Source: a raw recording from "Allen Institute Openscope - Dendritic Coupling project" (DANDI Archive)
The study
Awake, head-fixed mice free to run on a wheel watch a screen while a dual-beam two-photon mesoscope records two depths of a visual cortical area at once. Mice are habituated to visual sequences and natural movies, whose patterns are violated in later sessions, to ask whether coupling between apical dendrites and cell bodies depends on how well input matches predictions.

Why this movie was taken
One of many recordings, not chosen for what it shows; here movies play in their habitual forward direction. Female mouse 698808 (Rbp4-Cre;Camk2a-tTA;Ai93, 107 days), lateromedial visual area; GCaMP6f in layer 5 pyramidal neurons, brighter when calcium rises. Left: nominal 19 µm, aimed at apical dendrites; right: nominal 322 µm, aimed at cell bodies. Contrast is fixed but set separately; bright cells can ghost at the same spot in the other panel. Motion-corrected and denoised by the authors; 3 raw frames (9.5 Hz) averaged, about 0.32 s per frame, 0 to 50.11 s, so brief events are blurred. Scale not recorded. Movies: 'flower' 0.7-9.7 and 10.7-19.7 s, 'worms' 20.7-29.7 s, 'Touch of Evil' 30.7-39.7 s, 'worms' 40.7-49.7 s; blank screen between. Running (cm/s, 2.5 s means): 33 0 16 40 8 0 1 10 20 0 0 3 1 27 30 46 4 0 1 0.

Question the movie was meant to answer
Does calcium signal change in either plane during movies, blanks or running, and do the two planes change together?

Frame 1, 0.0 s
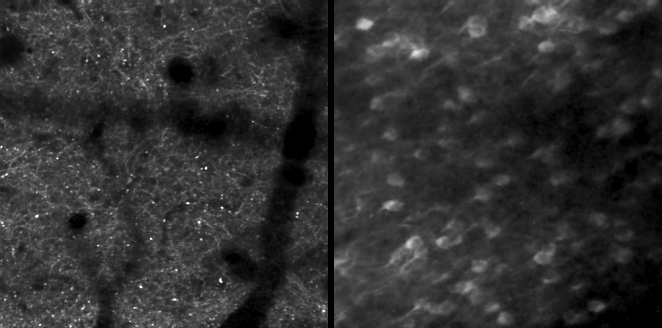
Layer 5 pyramidal neurons gather inputs at two ends: the soma and basal dendrites, and an apical tuft that branches near the cortical surface. In other work, feedback and associative axons contact the tuft, and coincident tuft and somatic drive can trigger dendritic calcium spikes and bursts. Back-propagating spikes also carry somatic activity upward. The experiment asks whether GCaMP6f calcium in the two compartments rises together during familiar movies, blanks and running.

In the superficial plane, labelled neurites form a dense mesh of thin processes and bright puncta, probably tuft branches with some axons, interrupted by unlabelled blood vessels. In the deep plane, many somata have dim centres, as expected when the indicator fills cytoplasm but is largely excluded from the nucleus. Slanting processes beside them are probably dendrites cut obliquely. Somata are dimmer on the side beneath the large superficial vessel, which may absorb light, so dimness there need not mean low activity.

The mouse faces a blank screen just before 'flower' and is running on average, a state that often raises visual cortical arousal. A few somata and puncta are much brighter than their neighbours, but one frame cannot separate active calcium from higher indicator expression, and tuft branches cannot be matched to their somata.

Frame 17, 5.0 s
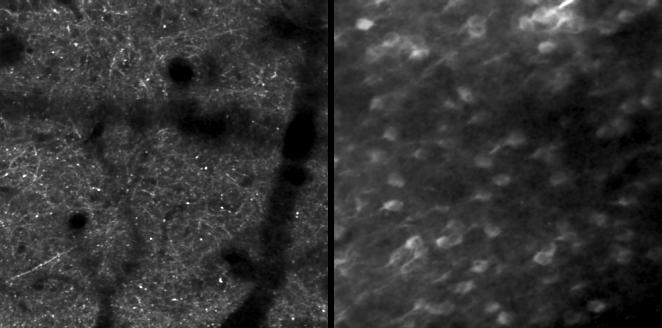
Layer 5 activity during 'flower' is sparse: single neurons fire briefly while most neighbours hold a steady baseline. One soma brightens at 0.9 s, just after movie onset, and peaks at 1.3 s; another flares at 2.5 s. Each loses most of its signal within about 0.6 s, as expected for GCaMP6f after a short spike burst. The steadily bright soma near the field's edge does not flicker, so its level probably reflects high expression or persistently raised calcium.

At 4.7-5.0 s both planes become active in step. In the superficial plane, several separate short branches brighten together, and a long beaded process joins at 5.0 s; they are probably tuft segments carrying dendritic spikes or back-propagated activity, although some could be axons. In the deep plane, a thick slanting process beside the crowded somata, cut off by the field's edge, rises at 4.7 s and peaks at 5.0 s, and a thin process joined to a dim soma follows. The thick process and the short branches could belong to one neuron, but one coincidence cannot show it. Mean running rises from 0 to 16 cm/s around then, so arousal or movie content could be a common drive.

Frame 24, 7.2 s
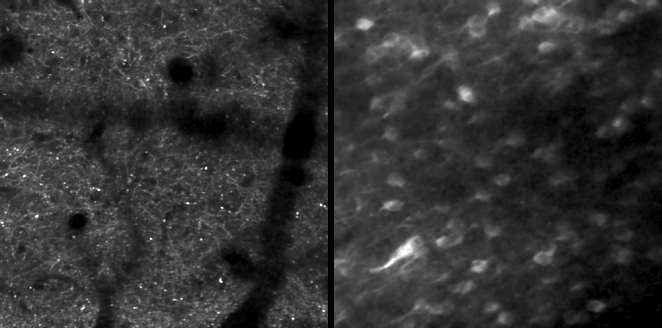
Layer 5 neurons keep firing in turn rather than as a population, and the two planes are active at only partly overlapping times. In the tuft plane, the beaded process fades by 5.7 s, just as a different set of branches flashes in scattered clusters; these hold through 6.0 s and have mostly faded by 6.3 s. Such brief, simultaneous lighting of branch clusters suggests tufts invaded by back-propagating spikes or generating dendritic spikes.

In the deep plane, the dim soma and its process brighten at 5.4 s; the process then dims while the soma stays bright, plausibly because thin dendrites clear calcium faster. A soma on the dimmer side and another cut off by the field's edge rise at 5.7 s and peak at 6.0 s, in step with the branch flash, so one of them could own some of those branches. By 7.2 s, one clustered neuron flares through soma and tapering dendrite within a single frame, probably a burst, alongside a second, separate soma. No comparable flash appears in the tuft plane, but those neurons' tufts may lie outside the field. The mouse averages 16 cm/s, yet most somata stay at baseline, so running is not recruiting them uniformly.

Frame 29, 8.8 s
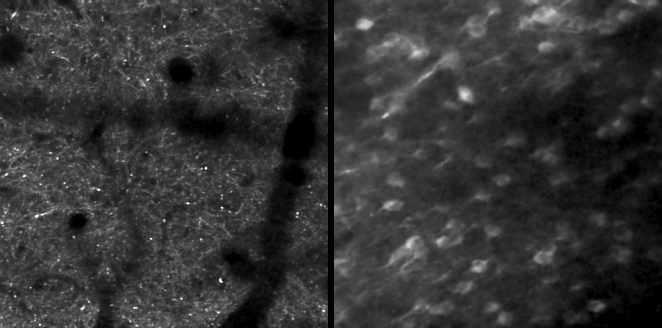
Deep-layer activity keeps passing from cell to cell. The clustered neuron's dendrite fades within about 0.6 s and its soma settles more slowly, which fits a burst that has ended and faster calcium clearance in the thinner process. The separate soma already rising at 7.2 s surges by 7.6 s, holds through 7.9 s and then declines over nearly a second. That outlasts the dendritic flash, so it probably fired a longer spike train. The superficial plane stays near baseline throughout this surge, so strong somatic output had no visible tuft counterpart in this field.

By 8.8 s, a long slanting process running from a dim soma brightens along its length, following a faint rise at 8.5 s, and other thin deep processes light up too. In the same frame, two short superficial neurites brighten. This overlap could reflect shared drive or back-propagation, but no connection can be traced. Running now averages 40 cm/s, yet most somata remain steady, again arguing against uniform recruitment by locomotion.

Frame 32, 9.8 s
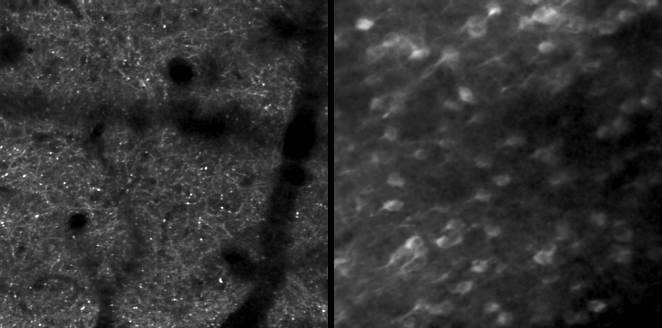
Layer 5 activity is winding down cell by cell as 'flower' ends, with one new brief somatic event. The slanting process loses most of its calcium signal over about a second. Its middle stretch dims first, while the end joining the dim soma and a bright spot beyond its far end stay raised until 9.5 s. Unequal clearance in thick and thin segments, or continued firing in a separate neurite at that spot, could explain this. The separate soma that surged at 7.6 s continues its slow decline.

A small soma near the field's edge rises at 9.1 s, peaks at 9.5 s and has dimmed by 9.8 s, probably after a short spike burst. The two superficial neurites are already back near baseline by 9.1 s, and no tuft flash accompanies this new burst, so overlap between planes remains partial.

These declines began before the movie ended at 9.7 s and while running averaged 40 cm/s, so neither blank onset nor stopping is needed to explain them.

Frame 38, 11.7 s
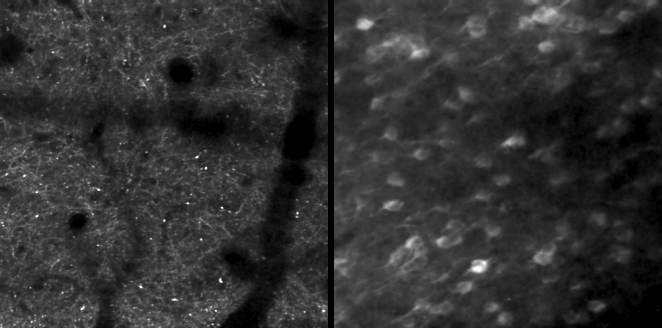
Layer 5 neurons keep firing one at a time through the blank and into the second 'flower' showing. A neuron cut off by the field's edge flares at 10.1 s, still glows at 10.4 s and is nearly gone by 10.7 s, so some somatic output continues without a movie.

Another soma rises by 10.7 s, surges at 11.0 s and then declines through 11.7 s while a different soma lights up. It is the same soma that flared at 0.9-1.6 s, just after the first 'flower' began. Firing at the same moment in both showings, although the mouse averaged 33 cm/s in the first and 8 cm/s in the second, makes a response to this movie's opening likely, but two repeats cannot exclude chance. Its dim nuclear centre, masked at the peak, reappears as cytoplasmic calcium falls.

The dim soma joined to the slanting process fades toward baseline. A few superficial puncta brighten from about 11.0 s, but no extended tuft branches flash with these somata. Mean running falls from 40 to 8 cm/s without shutting down this sparse activity.

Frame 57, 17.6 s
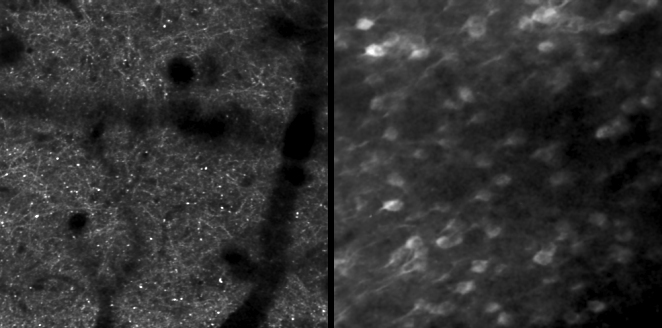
While the mouse is nearly still, averaging 0 to 1 cm/s from 12.5 to 17.5 s, layer 5 output stays sparse and a tuft fires in step with a deep process. Running is therefore not needed for either. The soma that flared at 11.7 s is dim by 12.6 s, when its neighbour is bright; that neighbour stays high until about 13.6 s and then fades, suggesting prolonged or repeated spiking. Another soma peaks at 14.5 s.

At 14.8 s a set of extended superficial branches lights up across distant parts of the field, strengthens at 15.1 s and is mostly gone by 15.4 s. The thick slanting deep process beside the crowded somata, cut off by the field's edge, rises and peaks in the same two frames. At least five of these branches brightened with this same process at 4.7-5.0 s, so they probably belong to one neuron whose soma lies out of view. The two panels light at different positions, so crosstalk is not the explanation. Both events fall just over 4 s into 'flower', so the movie could be driving them.

At 16.7 s a clustered neuron lights up through soma and tapering dendrite, then returns near baseline by 17.6 s, when a soma in another cluster is bright. No extended branches accompany these two bursts; their tufts may lie outside this field.

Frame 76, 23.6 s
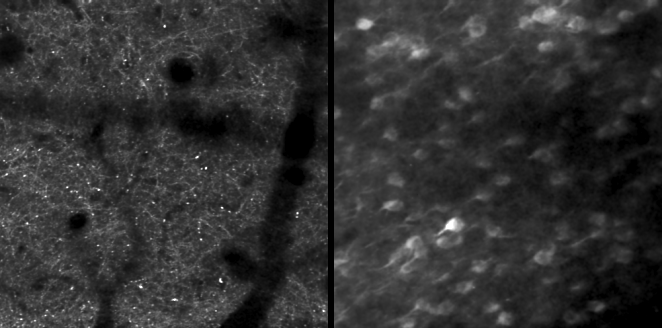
Layer 5 output stays sparse as the second 'flower' ends and 'worms' begins, and part of the first showing's ending repeats. The clustered soma that was bright at 17.6 s dims by 18.6 s, when a neuron among the crowded somata at the field's edge flares strongly; it fades toward baseline by 20.8 s, consistent with a strong burst followed by calcium clearance. The bright spot beyond the slanting process lights at 18.6-18.9 s and the small soma near the field's edge peaks at 19.5 s. The same two peaked in the same order at 8.8 and 9.5 s, about 8.2 and 8.8 s into 'flower' both times, so film content probably drives them.

At 20.2 s, with the screen blank, the clustered neuron with the tapering dendrite fires again through soma and dendrite and is fading by 20.8 s, so strong output needs no movie.

From 20.8 to 22.7 s, around 'worms' onset and with running averaging 20 cm/s, only weak somatic rises appear, so neither visibly recruits the population. By 23.6 s, with running averaging 0 cm/s, one soma and its short tapering process light up, probably another burst. The tuft plane shows only changing puncta and no extended branch flash.

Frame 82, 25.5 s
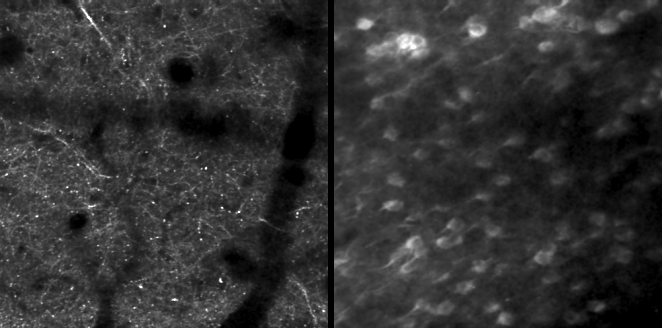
The tuft plane becomes strongly active while the mouse sits still during 'worms' (mean running 0 cm/s), so neither running nor movie onset is needed. Three different sets of branches light up in turn: scattered segments appear at 24.0 s, strengthen at 24.3 s and mostly fade by 24.6 s; a second set flashes at 24.9 s; a third, including long slanting processes, lights by 25.5 s. Each is probably the tuft of one or a few neurons, invaded by back-propagating spikes or firing dendritic spikes.

The second set includes the branches that fired at 5.0 and 15.1 s, and the same thick deep process at the field's edge rises with them at 24.6 s and peaks at 24.9 s. Three joint events, two at rest, make it likely that these belong to one neuron and that its deep dendrite and tuft fire together. Here it fires about 4 s into a different movie, so the event is not specific to 'flower'.

Deep somata fire in sequence too. The soma with the tapering process peaks at 24.0 s and then dims. Another surges at 24.9 s and is declining by 25.5 s, while neurons in the crowded group rise from 25.2 s. The first soma was already bright before its accompanying tuft flash began, which argues against those branches triggering its burst.

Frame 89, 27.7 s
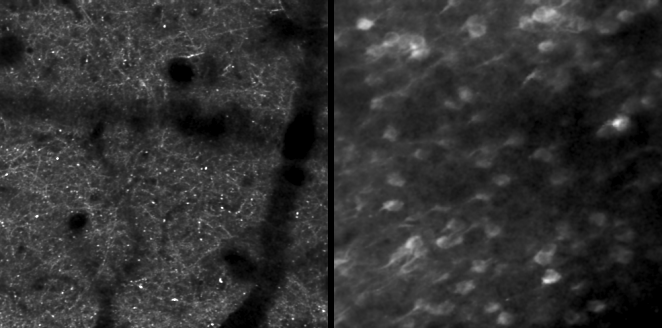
The tuft plane falls quiet while deep neurons keep firing in sequence, so the close overlap seen around 25 s does not last. The third set of branches has mostly faded by 25.8 s and is near baseline by 26.2 s.

In the deep plane, a clustered neuron fires through soma and tapering dendrite. Both rise strongly in the same frame at 25.8 s and peak at 26.2 s; by then the dendrite had been nearer its own maximum (over 80%) than the soma (about two thirds). By 26.5 s the dendrite has lost more than half its signal while the soma keeps about two thirds, as expected if calcium enters and clears faster in a thin process than in a bulky soma. The sampling shows no dendritic lead. As the crowded group dims, one of its members surges at 26.5 s and stays high at 27.1 s, suggesting a longer spike train. A third soma brightens at 27.1 s and a fourth rises from 27.4 s.

No extended tuft flash accompanies the first three. By 27.7 s, short superficial segments and a thin deep process light up with the fourth, but no connection is traceable. Running averages 0 to 3 cm/s, so this succession needs no locomotion.

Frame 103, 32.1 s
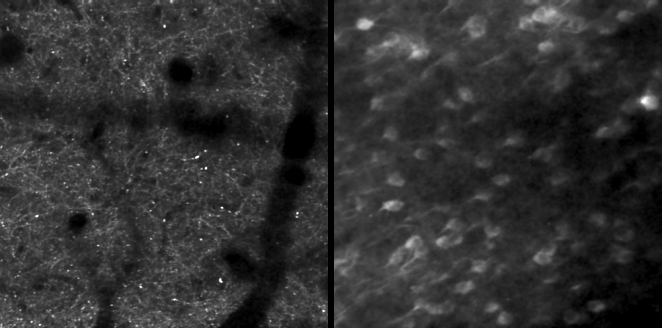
A layer 5 tuft, or a few tufts, fires strongly while the deep plane is winding down, the reverse of the earlier somatic bursts without a tuft flash. At 28.4 s a long, thick superficial process and several distant branches light up together, and nearly all have faded by 29.3 s. This synchrony suggests a regenerative dendritic spike or invasion by back-propagating spikes. Meanwhile the two deep somata bright at 27.7 s are fading and no new one flares. The parent soma may lie outside this field, so a tuft event without somatic firing cannot be concluded.

At 29.3 s a thin deep process lights up, and by 29.9 s a dim, soma-like body beside it is faintly raised; both fade by 30.6 s. A short superficial neurite brightens at 29.3 s too. Deep somata then stay near baseline through the blank and into 'Touch of Evil' until one at the field's edge flares at 32.1 s, over a second after onset, with the mouse nearly still (1 cm/s). The new movie therefore evokes no visible population-wide response.

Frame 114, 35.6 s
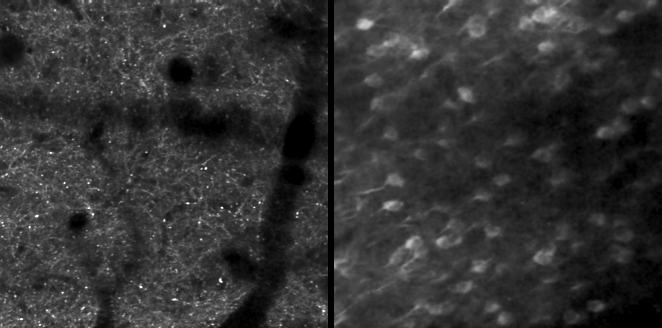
Layer 5 firing again passes between neurons as mean running climbs from 1 to 27–30 cm/s, without visible population-wide recruitment. The soma that flared at 32.1 s fades over about a second. One member of a touching pair peaks at 32.8 s and dims as its partner brightens, most clearly at 33.7 s. These neighbours could share input, but their separate peaks suggest distinct spike bursts. Another soma surges at 34.4 s and has largely fallen by 35.0 s, a short burst without a matching tuft flash.

A soma and its thin process brighten at 33.4 s, dim, then light up again by 35.6 s, suggesting repeated firing that carries calcium into the dendrite. Other deep neurites and a small soma also rise then. In the superficial plane, a short neurite fades by 33.4 s, isolated puncta flash around 34 s and another short segment brightens by 35.6 s. No extended tuft lights up, so neither running nor these somatic bursts bring a broad rise there.

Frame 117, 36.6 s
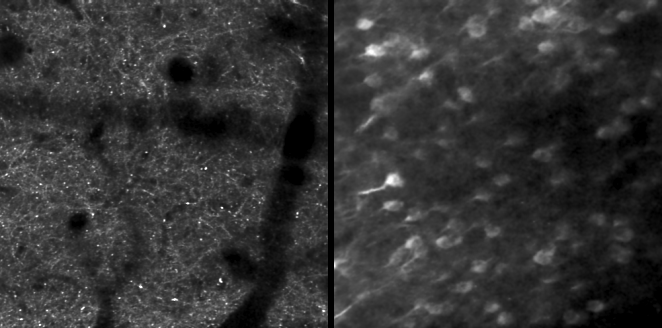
The layer 5 neuron that was firing again at 35.6 s builds a stronger response, and by 36.6 s several other deep neurons join it. GCaMP6f calcium climbs in its soma and attached process through 36.2 s and stays high at 36.6 s. Such a staircase fits repeated spikes adding calcium faster than it clears, with back-propagation probably filling the process. A separate slanting dendrite beside a dim soma brightens by 36.2 s, while that soma barely changes. Its calcium could be local, or the parent soma may lie at another depth.

At 36.6 s a soma in a cluster flares abruptly, two smaller bodies brighten and a deep process near the field's edge lights up. Short superficial branches beside the large vessel appear in that same frame, while the rest of the tuft plane stays near baseline. The shared timing suggests coupling or common drive, but no connection can be traced. Running averages 30 cm/s, yet most somata remain steady, so this cluster of events is still far from population-wide recruitment.

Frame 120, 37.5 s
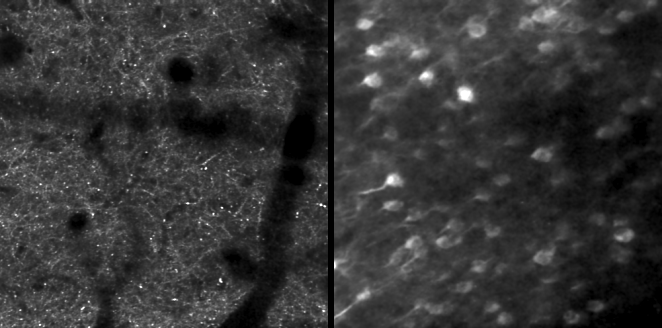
Layer 5 output becomes denser than in the preceding seconds, but neurons still start in a staggered order. The clustered soma that flared at 36.6 s reaches display saturation at 36.9–37.2 s and has dimmed only modestly by 37.5 s, so it probably fired a sustained train rather than one short burst. At 36.9 s a soma across the field flares, and the deep process near the field's edge brightens strongly; the process then dims while the small body it joins stays raised, again as expected if a thin dendrite clears calcium faster. By 37.5 s another soma jumps from near baseline to very bright within one frame, the same cell that surged at 7.6 and 34.4 s, and a neighbour near the edge rises with it.

The soma with the attached process declines only slowly, suggesting continued firing, while the separate slanting dendrite fades by 37.2 s.

In the tuft plane, only short segments and puncta change, with no extended flash. Running, averaging 30 cm/s, and film content could both raise excitability, but most somata remain steady.

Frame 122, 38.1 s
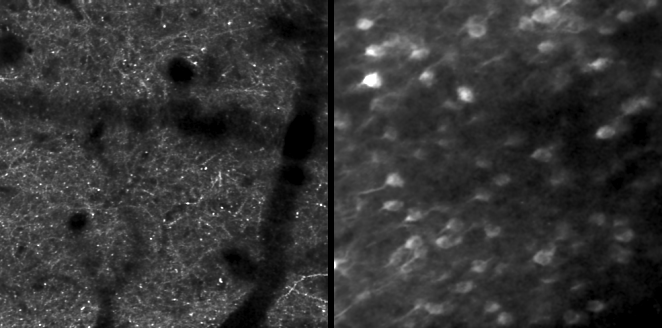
The tuft plane now joins the active deep plane. A forked neurite beside the large vessel is faintly raised at 37.8 s and lights along its branches by 38.1 s, while scattered segments in mid-field brighten and an earlier short segment fades. Calcium filling both arms of the fork suggests a regenerative dendritic spike or back-propagating spikes invading a tuft, although the neurite could be an axon.

Deep neurons overlap more than earlier but still peak in turn. The soma that jumped at 37.5 s declines, as do the soma with the attached process and the process near the field's edge. The neighbour that had begun to rise at 37.5 s surges by 37.8 s and stays very bright, fitting a strong or continuing spike train, and the clustered soma rises slightly again at 38.1 s. On the dimmer side of the field, one soma rises over both frames, and another flares mainly at 38.1 s.

These rises overlap the tuft event, but none can be linked to it. About 15 of some 80 active deep sites are raised at 37.8 s, the most in the recording so far. Running now averages 46 cm/s, also the highest; arousal or film content could be a shared drive, yet most somata remain steady.

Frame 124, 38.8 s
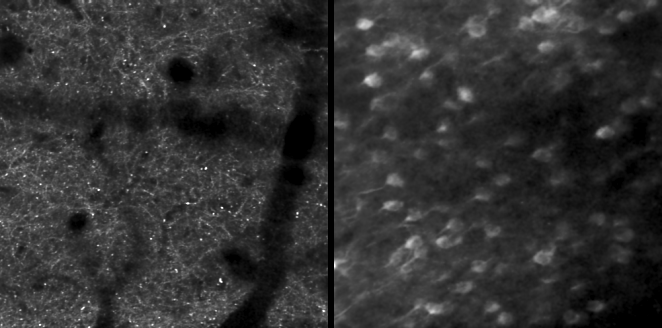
Both planes wind down together, although the tuft plane clears sooner. The forked superficial neurite has lost much of its GCaMP6f signal by 38.4 s and blends into the mesh by 38.8 s, and the mid-field segments also fade. This rapid loss along both arms fits one brief dendritic event or spike volley with no sustained firing after it. The strongest deep soma declines over the same frames but is still raised at 38.8 s, probably because a bulky soma clears calcium more slowly or because it fired longer. On the dimmer side of the field, the soma that flared at 38.1 s falls back quickly, while the one that had been rising stays bright.

New activity is modest: a soma at the field's edge peaks at 38.4 s and then dims, a small soma rises through 38.8 s, and a short superficial neurite appears near the large vessel. Running still averages 46 cm/s, so high speed alone does not sustain activity in either plane.

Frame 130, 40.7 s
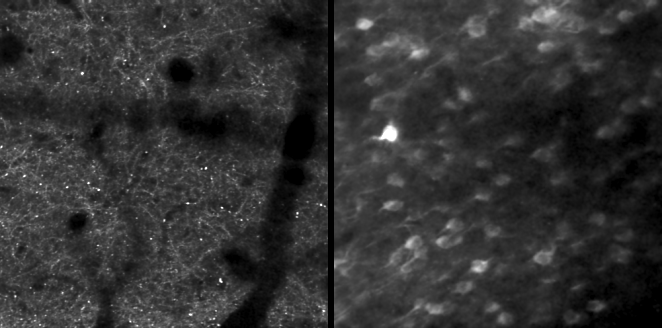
Layer 5 neurons keep handing over activity as 'Touch of Evil' ends, and one neuron then produces an exceptionally strong burst. A deep soma near the field's edge flares from 39.1 s and peaks at 39.4 s. A second soma peaks at 39.7 s, as a third, on the dimmer side, flares abruptly; both then fade within a few frames. Another soma brightens at 40.0 s and stays raised.

By 40.3 s, during the blank, a previously dim soma and its short process rise modestly, with the nuclear centre still dark. By 40.7 s they are intensely bright and the centre is masked, fitting a high-frequency spike train whose calcium spreads into the process. Because the rise precedes 'worms' onset at 40.7 s, the movie did not start this activity, though it could have strengthened it.

A few superficial puncta brighten alongside, perhaps boutons or spines, but no extended tuft branches flash. Mean running falls from 46 to 4 cm/s, so strong somatic output does not require sustained running.

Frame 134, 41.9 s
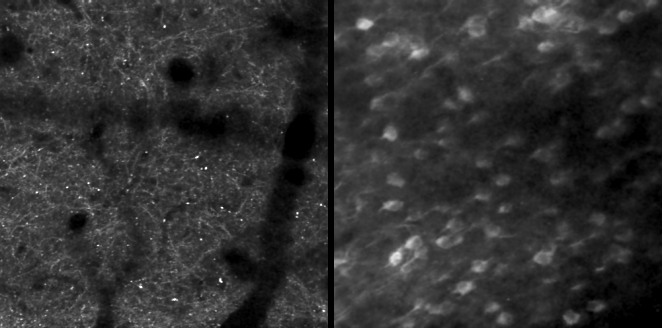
The exceptionally strong layer 5 burst ends early in 'worms', and firing passes to another cell. The soma and its process stay intensely bright at 41.0 s, although display saturation could hide an earlier change. By 41.3 s the process has shrunk to a short stub, while the soma fades more gradually and is still raised at 41.9 s. This fits a spike train that has stopped, with calcium clearing faster from the thin process.

Two other somata peak modestly at 41.0 s and then dim. A small body and a soma near the field's edge rise from 41.6 s, and by 41.9 s one member of a tight cluster flares abruptly while its neighbours barely change. Such selectivity argues against a uniform response to the movie.

In the tuft plane, a few isolated puncta light up by 41.9 s, perhaps boutons or spines, without an extended branch flash. Running averages only 4 cm/s, so this handover needs little locomotion.

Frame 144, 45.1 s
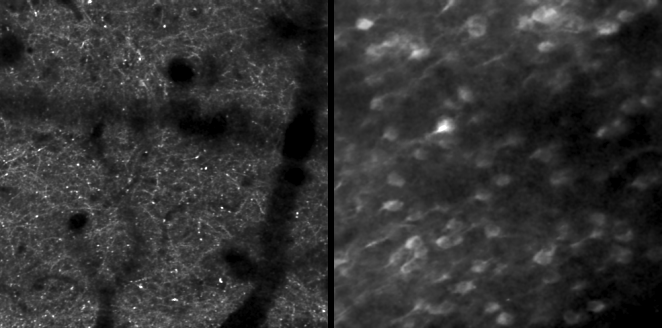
Layer 5 output falls into a lull in mid-'worms', then several neurons and neurites become active together. The cluster member that flared at 41.9 s drops by 42.5 s and is near baseline by 42.9 s, a short burst. The separate soma left over from the exceptionally strong burst has lost most of its signal by 42 s, with a weak tail to about 44 s. A thin neurite beside another soma flashes at 42.5 s and is gone by 42.9 s, with little change in that soma. Most somata then hold baseline through 44.4 s, despite continuing film.

At 44.8 s several superficial branches, some near the field's edge, light up together, including branches that flashed at 24.0–24.3 s in the earlier 'worms' showing. In the same frame a nearly invisible deep neuron begins to rise, and by 45.1 s it is intensely bright through soma and short process, fitting a strong burst. A soma on the dimmer side, separate thin neurites and other short superficial branches are raised then too. The branches peak before the soma, but their onsets share a frame and no connection is shown. Branches returning at nearly the same point of the same movie suggest film content as a drive. Running averages 0 cm/s, making locomotion an unlikely one.

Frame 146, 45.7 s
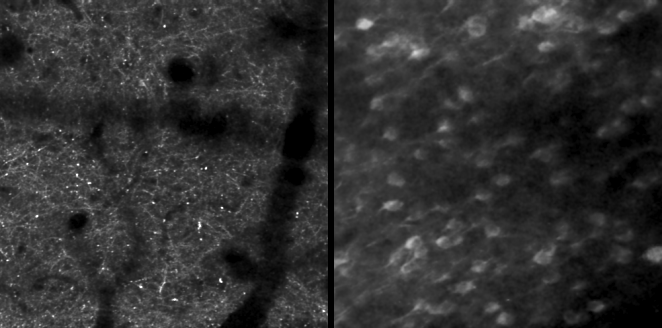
The intense layer 5 burst ends and firing passes to another neuron, while calcium signal in the tuft plane shifts to different neurites. The short process is close to baseline by 45.7 s, but its soma still holds about a quarter of its peak signal. The soma fell similarly after the burst at 40.7 s, to about a quarter 0.6 s after its last saturated frame, so decay gives no sign that this spike train was shorter. The process clearing before the soma fits faster calcium removal from a thin dendrite. The soma on the dimmer side and the separate thin deep neurites fade over the same frames, so the joint activity at 45.1 s was brief.

By 45.7 s a soma at the field's edge flares from near baseline within one frame. In that same frame two short superficial segments light up, the same two that accompanied this soma at 5.7–6.0 s. Two joint events out of two suggest that these segments belong to this neuron or share its drive. A group of puncta also brightens as others fade, perhaps axonal boutons. Running averages only 1 cm/s and the film continues, so neither a movie onset nor locomotion is needed for this handover.

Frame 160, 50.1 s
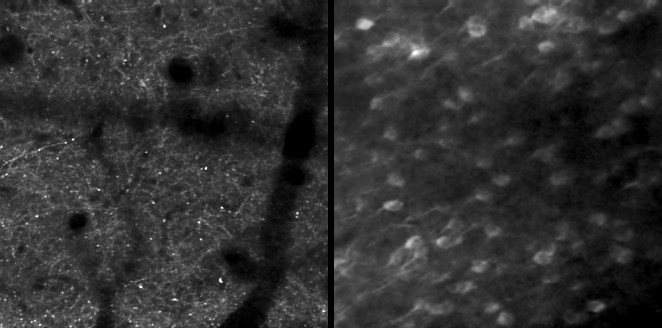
Layer 5 neurons keep firing singly to the end of 'worms', while a superficial neurite stays active into the blank. The soma at the field's edge is near baseline again by 46.3 s, a short burst. At 47.3 s a deep soma peaks as a short branched superficial neurite lights up beside a vessel; this soma also peaked at 27.4 s, so it fired about 6.6 s into both 'worms' showings. At 47.6 s a ring-shaped soma becomes intensely bright as the branched neurite peaks; both are fading at 47.9 s, and its dark nuclear centre is back by 48.5 s, so that burst was brief too. A clustered soma then flares at 49.5 s and is declining by 50.1 s.

A long beaded superficial process, faintly raised since about 43 s, strengthens gradually from 47.3 s and is still raised at 50.1 s. So slow a rise suggests repeated activity in a tuft branch or axon. Thin deep processes near the crowded somata are also slightly brighter at the end, but no link is traceable.

Running averages 0–1 cm/s. Across the recording, both planes are active during movies and at rest, somata also fire in blanks, and the planes overlap intermittently. A few branch sets recur with the same deep structure, but most remain unmatched.

